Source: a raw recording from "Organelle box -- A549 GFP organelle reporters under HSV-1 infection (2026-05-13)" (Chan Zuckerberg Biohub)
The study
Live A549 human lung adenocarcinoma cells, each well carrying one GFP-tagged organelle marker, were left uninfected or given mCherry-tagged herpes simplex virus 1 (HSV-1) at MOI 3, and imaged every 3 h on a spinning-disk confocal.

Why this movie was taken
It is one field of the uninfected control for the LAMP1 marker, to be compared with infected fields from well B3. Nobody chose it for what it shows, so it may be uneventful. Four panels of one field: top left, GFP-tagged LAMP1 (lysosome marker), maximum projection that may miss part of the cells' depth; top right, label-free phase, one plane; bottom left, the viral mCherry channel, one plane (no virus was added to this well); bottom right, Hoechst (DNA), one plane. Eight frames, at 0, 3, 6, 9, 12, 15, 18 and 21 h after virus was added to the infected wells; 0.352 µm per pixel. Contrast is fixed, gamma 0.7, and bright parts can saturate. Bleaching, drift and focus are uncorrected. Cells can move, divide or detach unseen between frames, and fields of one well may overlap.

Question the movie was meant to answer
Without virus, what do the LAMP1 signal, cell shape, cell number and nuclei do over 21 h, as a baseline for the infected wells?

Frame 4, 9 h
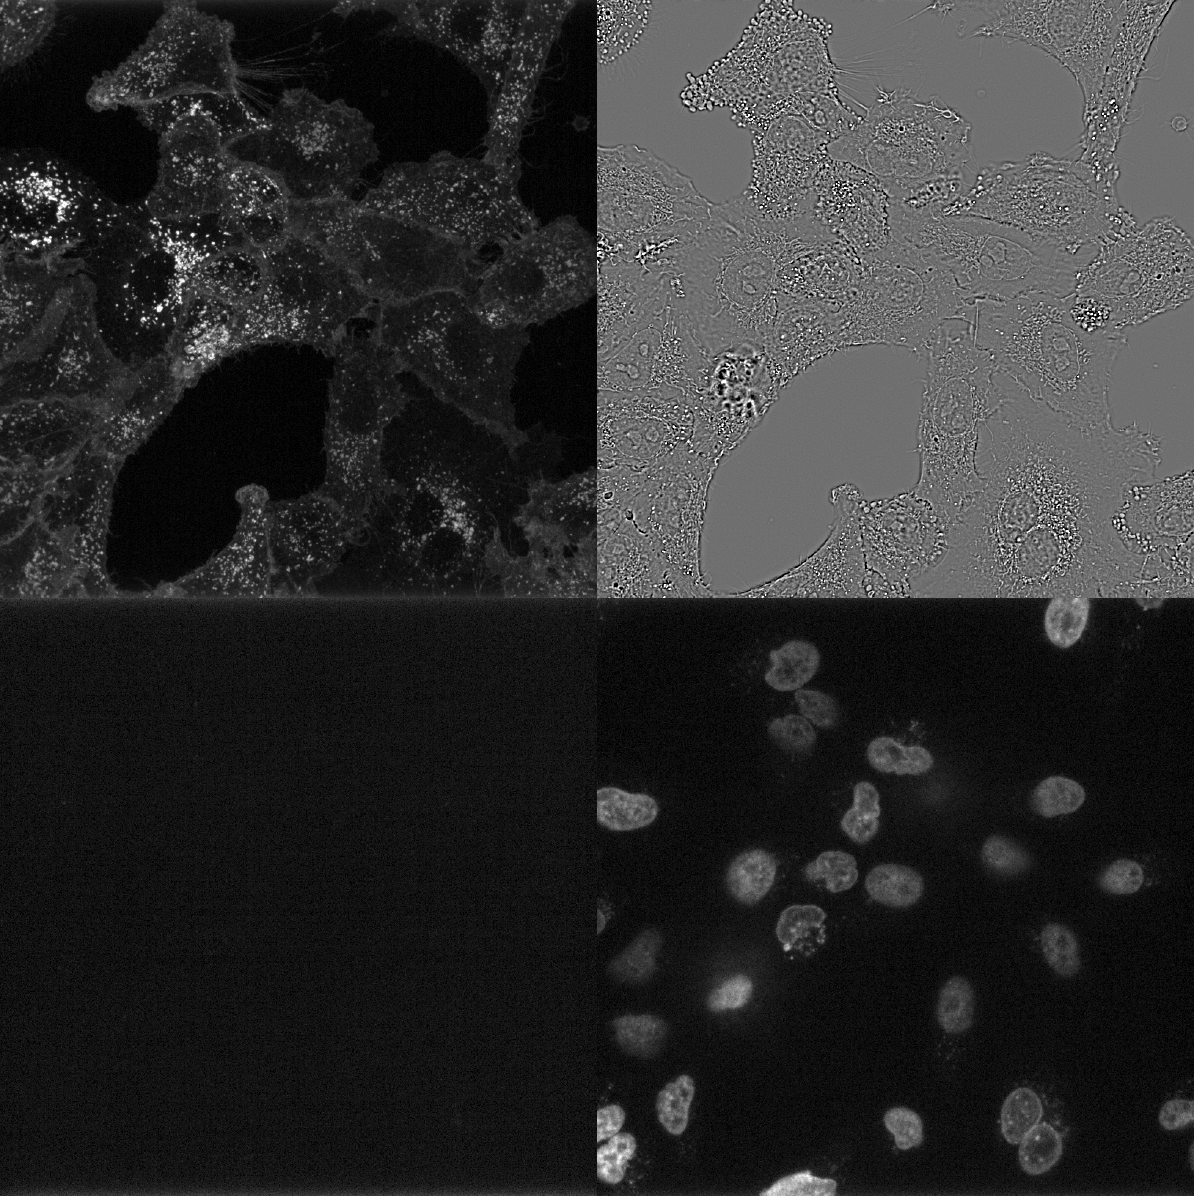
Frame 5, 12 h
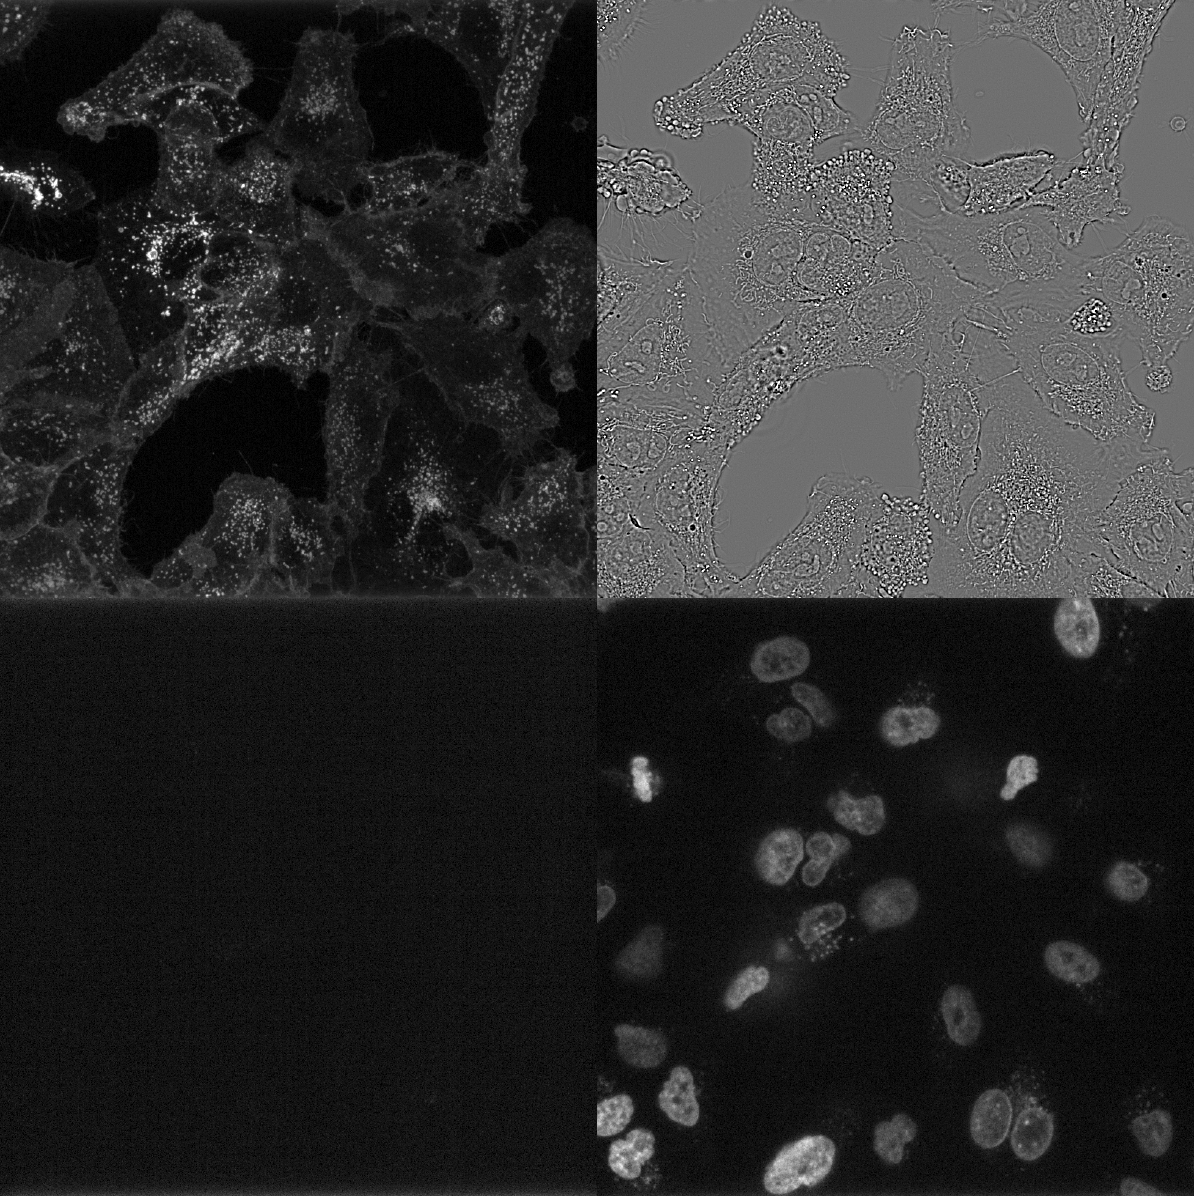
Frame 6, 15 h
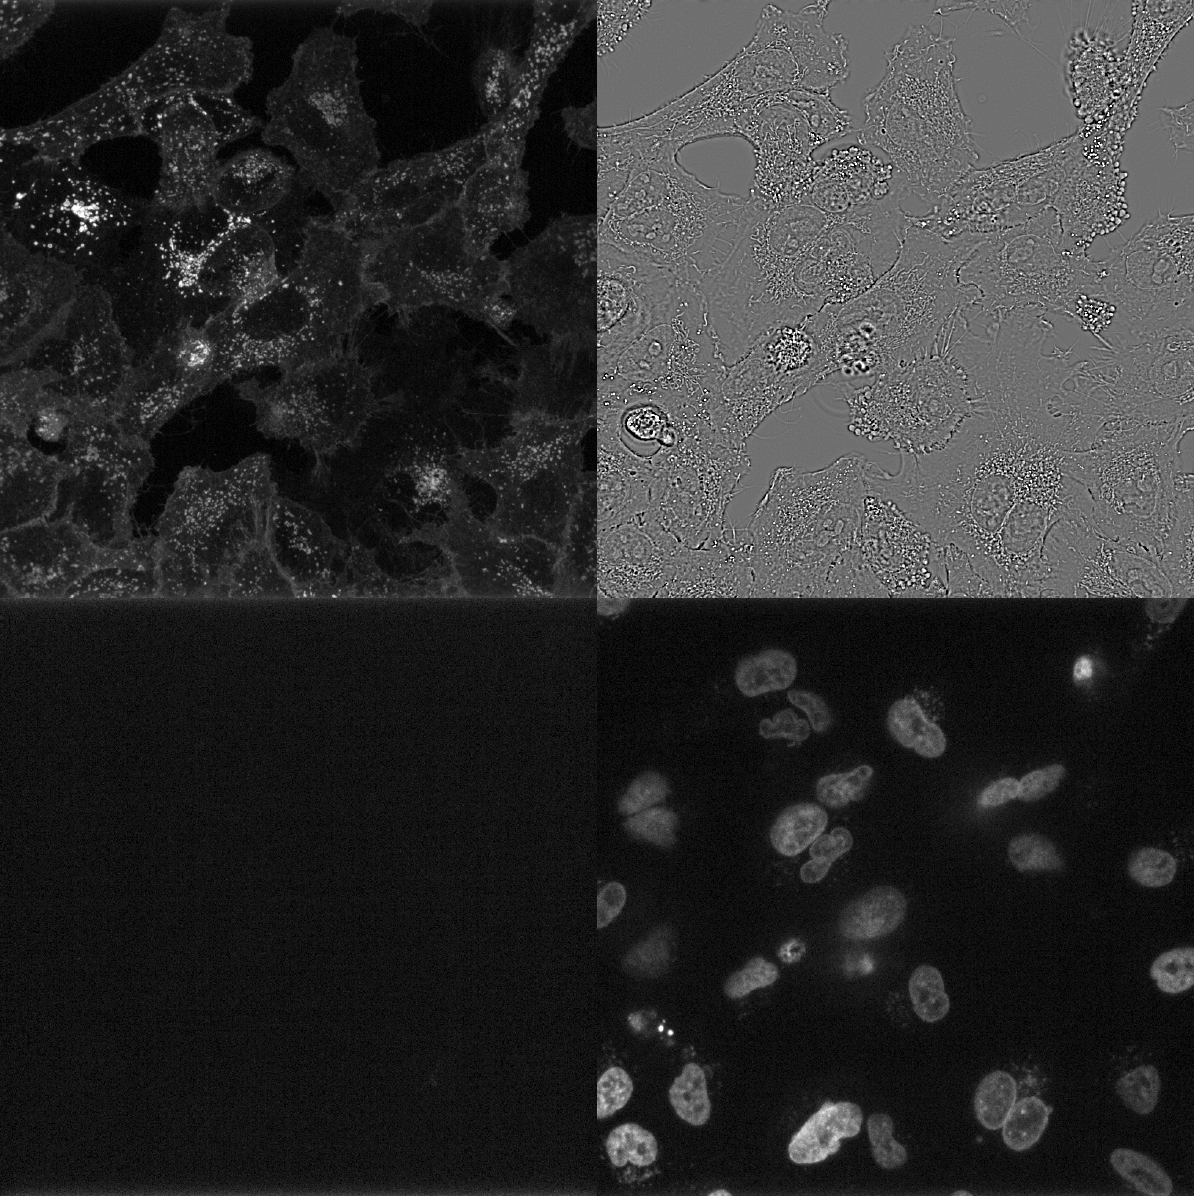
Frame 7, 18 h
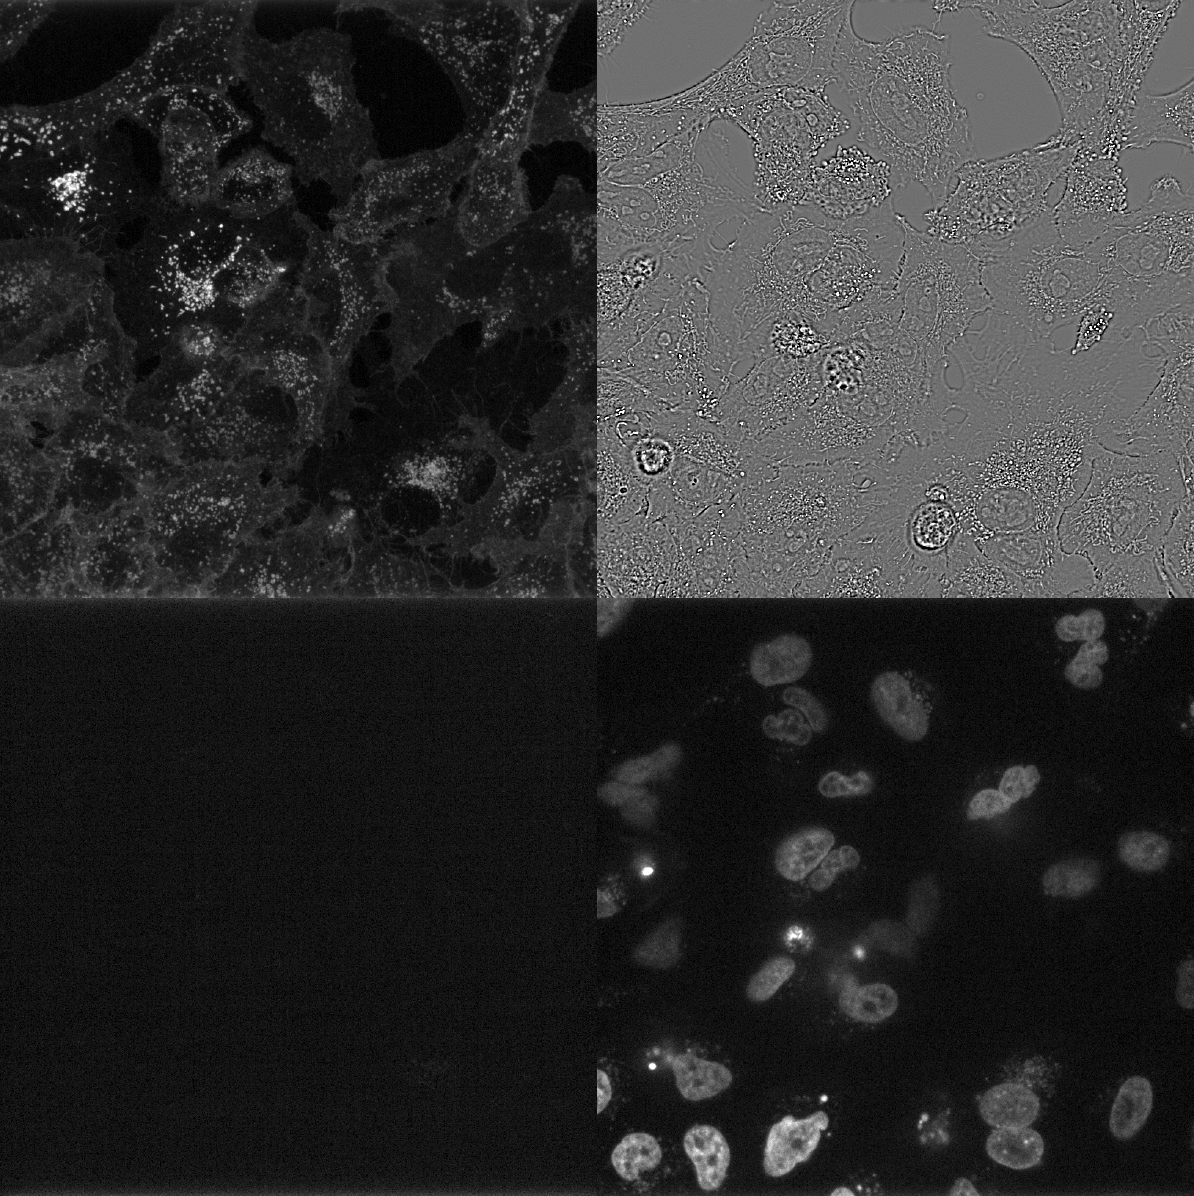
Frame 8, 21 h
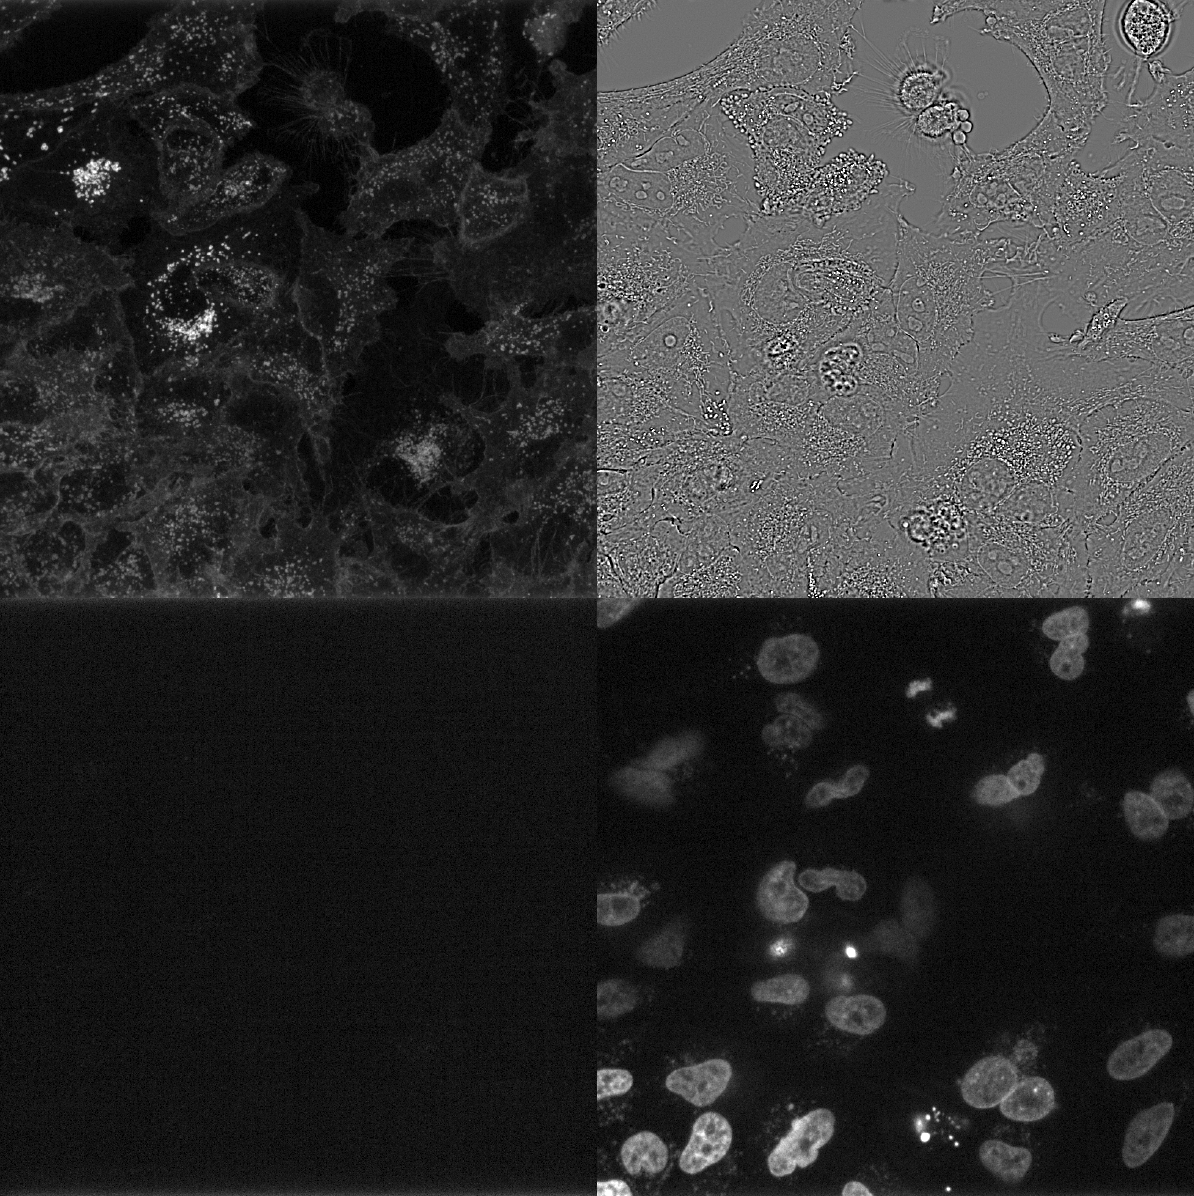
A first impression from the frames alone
Contracted or single nuclei are repeatedly replaced by two touching nuclei that stay together. Seen: the left-edge bar-like DNA (12 h) becomes two adjoining nuclei at 15-21 h. The compact nucleus on the central group's right side (12 h) becomes two touching lobes at 15-21 h. The compact top-right DNA (15 h) becomes an adjoining pair at 18-21 h. The large central nucleus (15 h) becomes two dim touching nuclei at 18-21 h. None of these pairs clearly separates in the remaining 3-6 h, whereas the possible daughters seen at 0 h were already about 16 µm apart and moved further apart. Known: failed cytokinesis makes binucleate cells, and Hoechst plus repeated short-wavelength exposure can disturb mitosis. Inference: the field may have a raised rate of cytokinesis failure or delayed daughter separation. Crowding, lobed nuclei or pre-existing binucleate cells could look the same. This would matter as a baseline, because paired nuclei could be misread as virus-induced fusion in the infected wells.

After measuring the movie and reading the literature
Touching nuclei after division in uninfected lung cells
In one uninfected field, three lung cancer cells whose DNA had condensed later showed two pressed-together nuclei; two of the three had no detectable wall between them at the end, which suggests but does not prove ordinary failed cell division.

The deciding tests are missing or mixed. No furrow or midbody can be seen at 3 h spacing, one Hoechst slice cannot give DNA content, and a boundary test on the LAMP1 signal supports failed cytokinesis in two of three candidate cells and opposes it in one.

All four reported replacements of one nucleus by two are in the pixels. Three follow condensed DNA: A at the left edge, B right of centre, C at the top right. Their nuclei stay 11-15 µm apart, touching, for the 3-6 h left. The fourth, D, shows no captured mitosis and has a GFP and phase line between its nuclei, so it is best read as two cells.

LAMP1-GFP also outlines the cell surface. I searched each interface for a continuous GFP ridge and compared it with 84 single-nucleus measurements. At 21 h B (1.7) and C (1.2) fall within that background, while A (15.4) and D (14.5) lie above its 95th percentile of 5.4. Against my reading, C scored 17.5 at 18 h, so its boundary either regressed or was a row of lysosomes; B at 18 h was marginal at 5.5 and its cell never rounded up. The test is also imperfect: a pair touching since 0 h scored 22.0 at 6 h, and D scored only 1.6 at 18 h. Projection can hide a tilted membrane or create a false one.

I therefore hold that at least one of three is truly binucleate (0.85) and at least two (0.55). Cytokinesis failure is the best explanation; closely packed daughters are the main rival, and a pair in field_A_3_6 stayed 15-18 µm apart for up to 9 h.

A raised rate is not shown. Three of four captured mitoses here ended touching, against none of four traced in field_A_3_6 and field_A_3_2, p about 0.07 by hand, chosen after seeing the events and all from one well. field_A_3_3 gave no traceable division. The cause is untested. Published work makes light or dye toxicity possible, but there is no unstained control.

One modest use remains: touching nuclei, including a pair present from 0 h, occur here without virus, and infected fields already show lobed or clustered nuclei at 0 h (viewed, not counted). Paired nuclei alone do not show viral fusion. The record is silent. Failed cytokinesis producing binucleate cancer cells is known; PMC5438690 is the nearest paper opened, and only another cell line and setting is added.

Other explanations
1. Separate daughters still pressed together: A 0.5, C 0.35, B 0.2; D 0.8. For: ridge in A at 21 h, C at 18 h and D at 21 h; a field_A_3_6 pair stays 15-18 µm apart for up to 9 h. Against: B and C have no ridge at 21 h.
2. Binucleate or lobed from the start: not for A-C, which show one nucleus first; it does fit the bottom pair touching from 0 h.
3. Fusion or a neighbouring nucleus sliding in: B 0.15 (no rounding; area 254 to 450 µm2 and single-slice Hoechst 262 to 430 between 9 and 15 h); A, C below 0.05; D 0.2.
4. Multipolar or tetraploid mitosis in C: 0.3, overlapping with failure; large parent, lobed daughters, ploidy untested.
5. Light or Hoechst as cause: 0.3, untested; no unstained or unilluminated control.
6. Artefact: 0.05 that the paired nuclei themselves are false, since phase and Hoechst agree. Missing or false boundaries are a larger risk: projected GFP can hide a tilted membrane under other layers or turn a row of lysosomes into a ridge.

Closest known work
Nearest opened: PMC5438690 (passages). Same: by time-lapse, chromosomes segregate, cytokinesis fails and binucleate cancer cells result. Differs: HeLa, Hek293 and TSA/pc spheroids, 24-28% binucleate at the spheroid surface, about 20% more than in 2D; not A549 monolayers. What is left as new here is only another line and condition, with at most 3 events.
PMC4910772 (passages opened): live imaging of nanotube-blocked cytokinesis in MDA-435 cells; virtually no multinucleate cells in the untreated control.
PMC10620154 (passages opened): strong light prolongs mitosis; passages seen do not report binucleation.
PMC6123973 (passages opened): states that Hoechst and repeated UV can cause damage responses and arrest.
Not opened, abstract openings only: PMC5962532 (SiR-Hoechst damage and G2 arrest); PMC6199859 (staurosporine-induced polynucleate A549); PMC11090133 (late cytokinetic regression in human hepatocytes).

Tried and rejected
Counting touching pairs by component solidity: also flags lobed nuclei, edge glow and merged neighbours, so not used. Integrated Hoechst: A 495 to 275, B 262 to 495, C 661 to 509, masks sometimes cut by the edge or merging neighbours; no ploidy conclusion. Interface maximum over nuclear median: inflated by lysosomes (8.1 in the pair touching since 0 h), replaced by the ridge test of a check, which also scored that pair high at 6 h. The 0 h mitoses in field_A_3_2 and field_A_3_3 and mitoses at 21 h were left out of the counts because daughters were uncertain or unseen.

